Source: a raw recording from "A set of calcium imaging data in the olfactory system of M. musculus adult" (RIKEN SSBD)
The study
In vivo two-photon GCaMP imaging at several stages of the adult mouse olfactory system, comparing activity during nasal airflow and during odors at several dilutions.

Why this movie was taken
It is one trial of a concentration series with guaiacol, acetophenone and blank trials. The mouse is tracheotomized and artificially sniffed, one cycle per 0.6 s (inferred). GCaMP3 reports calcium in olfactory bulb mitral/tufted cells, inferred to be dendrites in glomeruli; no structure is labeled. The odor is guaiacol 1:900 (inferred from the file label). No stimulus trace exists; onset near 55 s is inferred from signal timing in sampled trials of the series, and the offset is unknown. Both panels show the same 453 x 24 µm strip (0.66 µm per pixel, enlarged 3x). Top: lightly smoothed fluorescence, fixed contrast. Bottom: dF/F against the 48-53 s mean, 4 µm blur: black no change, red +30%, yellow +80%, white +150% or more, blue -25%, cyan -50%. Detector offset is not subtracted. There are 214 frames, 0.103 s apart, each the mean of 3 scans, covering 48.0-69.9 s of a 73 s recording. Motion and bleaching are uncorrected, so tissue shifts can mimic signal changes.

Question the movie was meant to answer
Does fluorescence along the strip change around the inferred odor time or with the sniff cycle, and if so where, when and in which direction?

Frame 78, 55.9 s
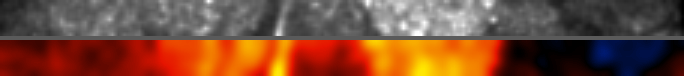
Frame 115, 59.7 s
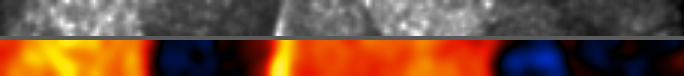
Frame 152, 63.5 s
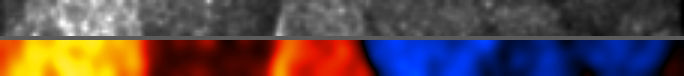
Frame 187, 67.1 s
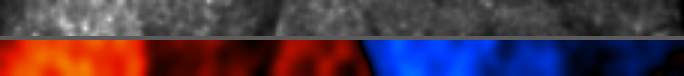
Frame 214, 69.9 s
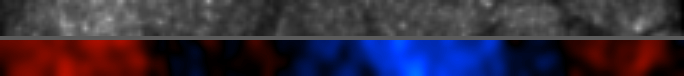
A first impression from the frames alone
Glomerular dendrites surge in the first stretch as the middle glomerulus shuts down. Seen: near 61.6 s GCaMP3 signal in the first stretch steps up from about 60% to above 90% and stays high for about 1 s. In the kymograph line the expected sniff trough within that second is weak or absent. The middle meanwhile falls from near average to about 24% below, and the curved process loses nearly half its excess. Earlier notes: similar events near this time occur in other odor trials, and faintly in the blank. Established: some juxtaglomerular neurons fire at odor offset. Inference: loss of odor-driven inhibition onto a still-driven glomerulus, a true offset input, or a flow transient at valve closure. The opposite signs in separate glomeruli make a uniform optical change unlikely.

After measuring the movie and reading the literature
Two smell-relay patches brighten when odor probably ends
In one mouse, two patches of smell-relay dendrites brightened for at least two or three sniffs (one of them sometimes for only one) at the moment the odor probably stopped, in all four odor trials examined; one patch also brightened for a single sniff in the one trial labeled odorless, so air-valve effects are only partly excluded.

What cannot be tested comes first: there is no valve trace, and no trial varies odor duration, so calling this an odor-offset response is an inference, and nothing here tests its cause.

The strip crosses several glomeruli whose mitral/tufted dendrites carry GCaMP3 (identity inferred in the record). In guaiacol 1:900, near 61.4 s, the leftmost stretch steps up 34 points, against at most 4 in 148 other frames, and loses its next sniff trough. A second stretch, just right of the curved process, steps up 23 points. The middle falls from +27% to -28%, and the process loses about a third of its excess. Tissue shift is near zero and texture persists. Averaging three scans can blur timing but not produce steps of opposite sign in neighbors.

Both stretches step up in 4 of 4 odor trials at 61.2-61.6 s, although sniff phase differs between trials. Around the same time, odor responses still running elsewhere end. The simplest inference is that odor stops about 61.3 s.

The first reader linked the surge to shutdown of the middle glomerulus. That is not required: in 2 of 4 odor trials the middle was already low and flat. Another inhibitory source is possible but untested.

Several measurements go against a pure odor-offset account. In the single blank the leftmost stretch also rises, for one sniff (+13 points). In absolute fluorescence that first sniff equals acetophenone and guaiacol 1:900 (64, 66, 70) and exceeds guaiacol 1:300 (16); odor trials separate only from the second sniff (55-129 against 17). The surge lasts only two to three sniffs in two guaiacol trials. The weakest guaiacol gives the largest step. The blank itself is brighter at baseline and has an odor-like response in the middle, so it is an imperfect control. In favor of odor dependence, the second stretch shows no step in the blank, and under acetophenone the leftmost rises from at or below baseline to a lasting excess.

I favor a glomerulus-specific enhancement after odor, in 2 of 7 stretches, with a valve-linked first sniff (about 60%). Central disinhibition and peripheral recovery remain open.

The nearest work I opened reports mitral/tufted cells signaling concentration decrements (PMC6397952); juxtaglomerular OFF cells are also known (PMC3578271), as are sniff-burst offset signals (PMC3610170). What I did not find in print is the same two territories stepping up after two odors while others fall. The source paper could not be opened; this is one mouse with one trial per condition, so I class it as a new case of a known kind.

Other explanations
1. Valve-closure flow transient alone, about 25% as sole cause. For: blank first-sniff rise equals two odor trials in absolute units; second and far show one larger sniff in the blank (z 3.3 each); in guaiacol 1:2700 the middle also rises at 61.16 s before collapsing. Against: mid-left steps in 4/4 odor trials, 0/1 blank; the blank is back to trend by sniff two; no sniff phase reset. Caveat both ways: the blank is not clean. Its middle rises +51% at the usual onset, which may be residual odor or flow, and its baseline is 1.4-1.8 times brighter in the first stretch and elsewhere than in odor trials, so cross-trial percentages are uncertain.
2. Peripheral recovery as concentration falls (receptor antagonism, depolarization block): one possible cause within the favored explanation, about 25%. For: two odors do it. Against simple block: the step is largest at the weakest guaiacol (62 vs 34 and 30), n=1 each.
3. Central disinhibition: another possible cause within the favored explanation, about 35%. For: odors suppress other stretches. Against: the middle is not the needed source; no inhibition was manipulated.
4. Motion, focus, gain, splice, display or averaging, under 3%: each frame is a mean of 3 scans at one rate throughout and the movie is a continuous excerpt, so averaging can blur timing by about 0.1 s but cannot make a one-glomerulus step; opposite signs with sharp borders; shifts near zero. The fixed 48-53 s baseline rescales but does not create the step; absolute values show it.

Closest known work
NEAREST, PMC6397952 (opened, passages): mouse mitral/tufted cells respond selectively to concentration increments or decrements, likened to ON/OFF, on a single-sniff scale; offered mechanisms include intrinsic adaptation, intrabulbar interactions and cortical feedback. Same: output cells signaling falling odor. Differs: single-unit electrophysiology, concentration steps, no map of neighboring glomeruli.
PMC3578271 (opened, passages): juxtaglomerular neurons with OFF calcium responses whose latency follows odor duration. Same: two-photon OFF calcium rise in the glomerular layer. Differs: individual juxtaglomerular cell bodies, not mitral/tufted dendrites; includes the duration test missing here.
PMC3610170 (opened, passages): M/T glomerular imaging; in awake mice odor offset can give apparent responses from sniff bursts. Differs: the rhythm here is imposed and does not shift.
PMC8127944 (opened, passages): extends its response window 1 s after the plume because inhibition is said to give rebound in tufted cells, citing another study. No surge shown in the passages read.
PMC8059884 (opened, passages): glutamate drive can return slowly after odor; no offset surge in the passages read.
PMC4919110 (opened, passage): caption notes amplified theta coupling after acetophenone response offset in a mitral cell of M71 transgenic mice.
PMC7335155 (opened, passages): sensory neuron antagonism; no offset or rebound passage found. PMC11908152, PMC12236928, PMC3027679, PMC8474650: opened, no match to offset terms. PMC4633092 not in the open collection.
LEFT AS NEW: the same two glomerular territories stepping up at the end of two odors while others fall; n = 1 mouse.

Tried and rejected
Middle shutdown as a necessary trigger: rejected, 2 of 4 odor trials.
Sniff-pump phase reset: rejected; an apparent phase change in a check came from fitting 1.613 Hz to a 1.665 Hz rhythm.
Motion: rejected, with a positive control; the acetophenone right-hand window after the event is unreliable because its pattern changed (r 0.25).
My earlier wording that the odor surge lasts several sniffs in every trial: withdrawn. In the first stretch it lasts about 2 sniffs in guaiacol 1:2700, 2-3 in 1:300, about 6 in 1:900 and at least 10 in acetophenone; mid-left in guaiacol 1:2700 is up for one sniff only and 1:900 for two.
Guaiacol 1:300 first sniff is only +7 points with sd 5, so on its own it is not significant; sniff two is +24.
Scaling with concentration: not increasing with strength, n=1 each.
Another trial was unavailable. One motion script failed and was rerun.

